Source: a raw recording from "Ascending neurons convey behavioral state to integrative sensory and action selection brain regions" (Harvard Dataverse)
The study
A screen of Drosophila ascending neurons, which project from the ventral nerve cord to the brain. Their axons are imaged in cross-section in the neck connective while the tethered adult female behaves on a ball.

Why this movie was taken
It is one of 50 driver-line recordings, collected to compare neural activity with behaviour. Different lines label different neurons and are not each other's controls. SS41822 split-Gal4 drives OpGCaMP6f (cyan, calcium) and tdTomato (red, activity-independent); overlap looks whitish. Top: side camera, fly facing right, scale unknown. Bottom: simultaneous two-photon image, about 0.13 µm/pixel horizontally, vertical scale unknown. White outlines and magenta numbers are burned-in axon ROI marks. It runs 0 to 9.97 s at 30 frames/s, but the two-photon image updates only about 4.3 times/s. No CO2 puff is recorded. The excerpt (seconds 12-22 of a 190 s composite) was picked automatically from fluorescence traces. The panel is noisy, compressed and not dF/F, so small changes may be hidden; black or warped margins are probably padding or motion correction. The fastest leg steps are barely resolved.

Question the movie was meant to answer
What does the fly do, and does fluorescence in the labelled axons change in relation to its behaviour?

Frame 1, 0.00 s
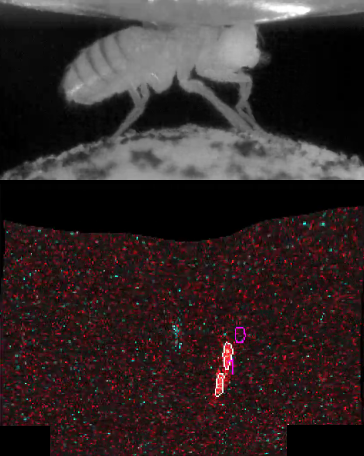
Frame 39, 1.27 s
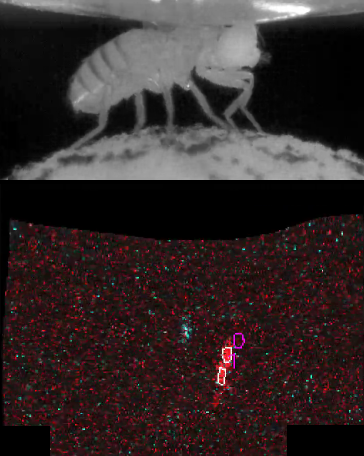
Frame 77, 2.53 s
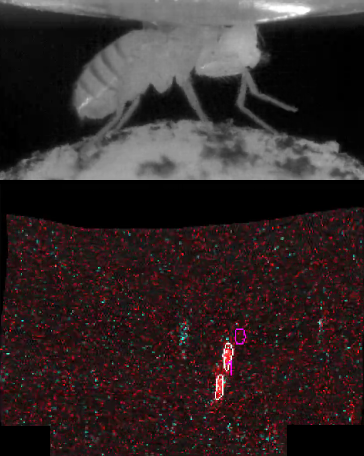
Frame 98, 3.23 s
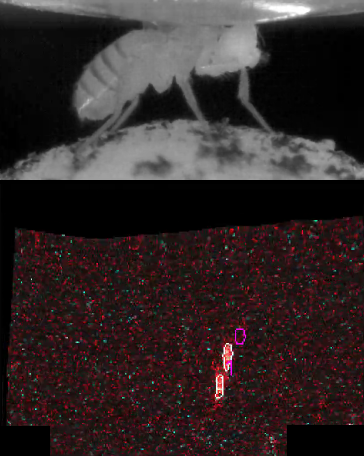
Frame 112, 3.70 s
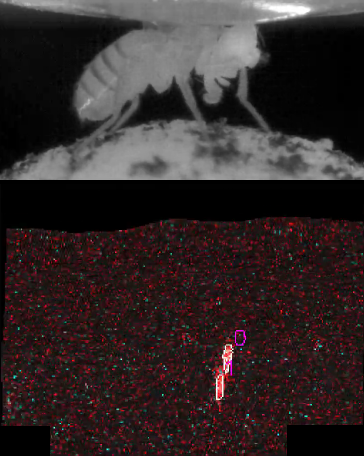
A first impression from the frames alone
An unoutlined process is bright in walking and dark in standing, opposite to the outlined axons. Seen: a patch near axons 0 and 1 has strong OpGCaMP signal and weak tdTomato through the first walk. It fades at 2.80 s and is nearly gone at 3.03 s after the halt, stays dark while the fly stands, returns faintly at 8.60 s when stepping resumes, and is full by 8.84 s in the same place. Its weak tdTomato changes much less. Inference: a faintly labelled axon or bundle is active in walking while the outlined axons are active at rest, so one driver line may send the brain two opposed state signals. The patch carries no ROI mark, so an ROI-based analysis could miss it. Alternatives are out-of-focus tissue moved by stepping, or autofluorescence that enters the plane only in the walking posture.

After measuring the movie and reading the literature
Unmarked neck fibre active when the fly walks
In one recorded fly, a faint, unmarked nerve fibre in the neck shows a strong calcium signal in both walking bouts and almost none while the fly stands, while the two marked fibres beside it change more modestly the other way.

What cannot be tested comes first. There is one fly, two walks and one stand; no second SS41822 movie, raw channels, GFP control or tracing. The circular-shift test is marginal: 4.8% of shifts match or exceed the observed correlation. The claim is therefore about this recording.

Within it, the patch is unmistakable. Its green, above local background, is 20.1 walking and 1.6 standing; 16 of 16 walking images exceed all 23 standing images. None of 213 control boxes changes by much more than 2 units, against 19. At the same site tdTomato persists through the stand (5.3, versus 7.4 in walking), above all 77 control sites. So something labelled stays in the plane while its calcium signal disappears.

The time course resembles calcium: green falls 24, 11, 4, 3 over successive images after the halt, tau about 0.28 s, and follows motion best at one image's lag. Movement is the chief rival. Field displacement alone explains 21% of the patch variance, against 89% with walking included, and equally displaced walking images stay bright. A weak left-edge dependence, the dim first image, and slight residual image change after the halt count against me; green-only tissue beside a static red spot is not excluded.

Both outlined axons are greener in standing. My first halo measurement was contaminated: beyond 2 px from the marks there is no difference. At the axon midline, however, green rises 80 to 111 and 75 to 118 with red flat, and survives correction for outline size. Patch and axons do not covary within either state: this is a state difference, not moment-to-moment reciprocity.

Could processing have produced it? Averaging did not, since single held images show the patch. Registration or display scaling is unlikely given steady surroundings. The excerpt was chosen from fluorescence traces, which could favour state-related changes in the outlined axons and limits generality; it does not explain the patch's change within the excerpt.

The best explanation is a weakly labelled walk-active fibre. Whether it ascends, is off-target or belongs to the same class is untested; 'two opposed signals to the brain' is inference. Omission through weak tdTomato is plausible from AxoID's Methods but untested.

Other lines are not controls: 0 of 4 show a comparable patch, and only two of these are informative.

Nearest known is PMC10076225, which already reports walk and rest ascending neurons and does not name SS41822 in its text; its figures were unavailable. What remains new is one unoutlined fibre in one fly: real and a practical warning, but a new case of known biology.

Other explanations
1. Tissue moved out of the imaging plane by stepping or posture: about 9%. For: field warping in walking; left-edge correlation 0.40/0.31; the red spot is weak in single images. Against: red persists at 5.3 where proportional loss predicts about 0.6; displacement alone explains R2 0.21 against 0.89 with state; graded decay.
2. Autofluorescent or GCaMP-only tissue entering the plane beside a static red spot: about 5%. For: patch is far greener than the axons. Against: same position in both bouts, graded decay.
3. Display scaling, compression, registration or averaging: about 2%. Against: visible in single held images; ring green constant; controls within about ±2.2.
4. Real neural signal but descending or sensory, not ascending: about 25% within the neural explanation; not separable here.
5. Second member of the same AN class rather than off-target cell: not separable.
6. Opposed axon change produced by burned-in outlines: it did produce the halo part, but the midline change survives correction for outline size with red flat.

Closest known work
Nearest: PMC10076225 (opened, in passages). Same: assay, dataset, and the existence of walk ANs (SS29579) and rest ANs (SS27485). Differs: those examples come from different lines. Left as new: an unoutlined, weakly red, walk-active fibre in SS41822 beside two axons that are greener in standing, in one fly.
PMC6197219 (opened, in passages): MAN split-Gal4 labels a dorsal and a ventral pair; analysis follows the dorsal pair because it 'showed conspicuous changes in activity'. Same: one line, fibres behaving differently. Differs: no opposed walk/rest tuning; both pairs recognised.
PMC10168698 (opened, in passages): walk activates most of the brain while a serotonergic AVLP component under Trh-Gal4 is inhibited. Same: opposed walk signals under one driver. Differs: brain, not neck connective.
PMC11759409 (opened, in passages): split-Gal4 resource; many lines have off-target expression. No returned passage named SS41822.
PMC12222017 (opened, in passages): connectome; ANs not systematically matched to light microscopy. No returned passage named SS41822.

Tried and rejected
Automatic interior fill failed because outlines are not closed; replaced by red-rich and halo masks. The halo measure was then rejected: beyond 2 px from the marks the walk/stand difference vanishes (32.2 versus 32.1); replaced by a midline measure corrected for outline size. Search for the patch shifted elsewhere in sampled standing images: only noise-level maxima. Displacement regression. Within-state patch-axon coupling: none. Proboscis extension (3 in the stand): correlation with patch -0.30 and with axon core -0.50 over 23 standing images; exploratory, not pursued, and no patch rise. First automatic walk/still split of other movies was inadequate for SS30303 and SS25451; redone by hand for the three that walk.

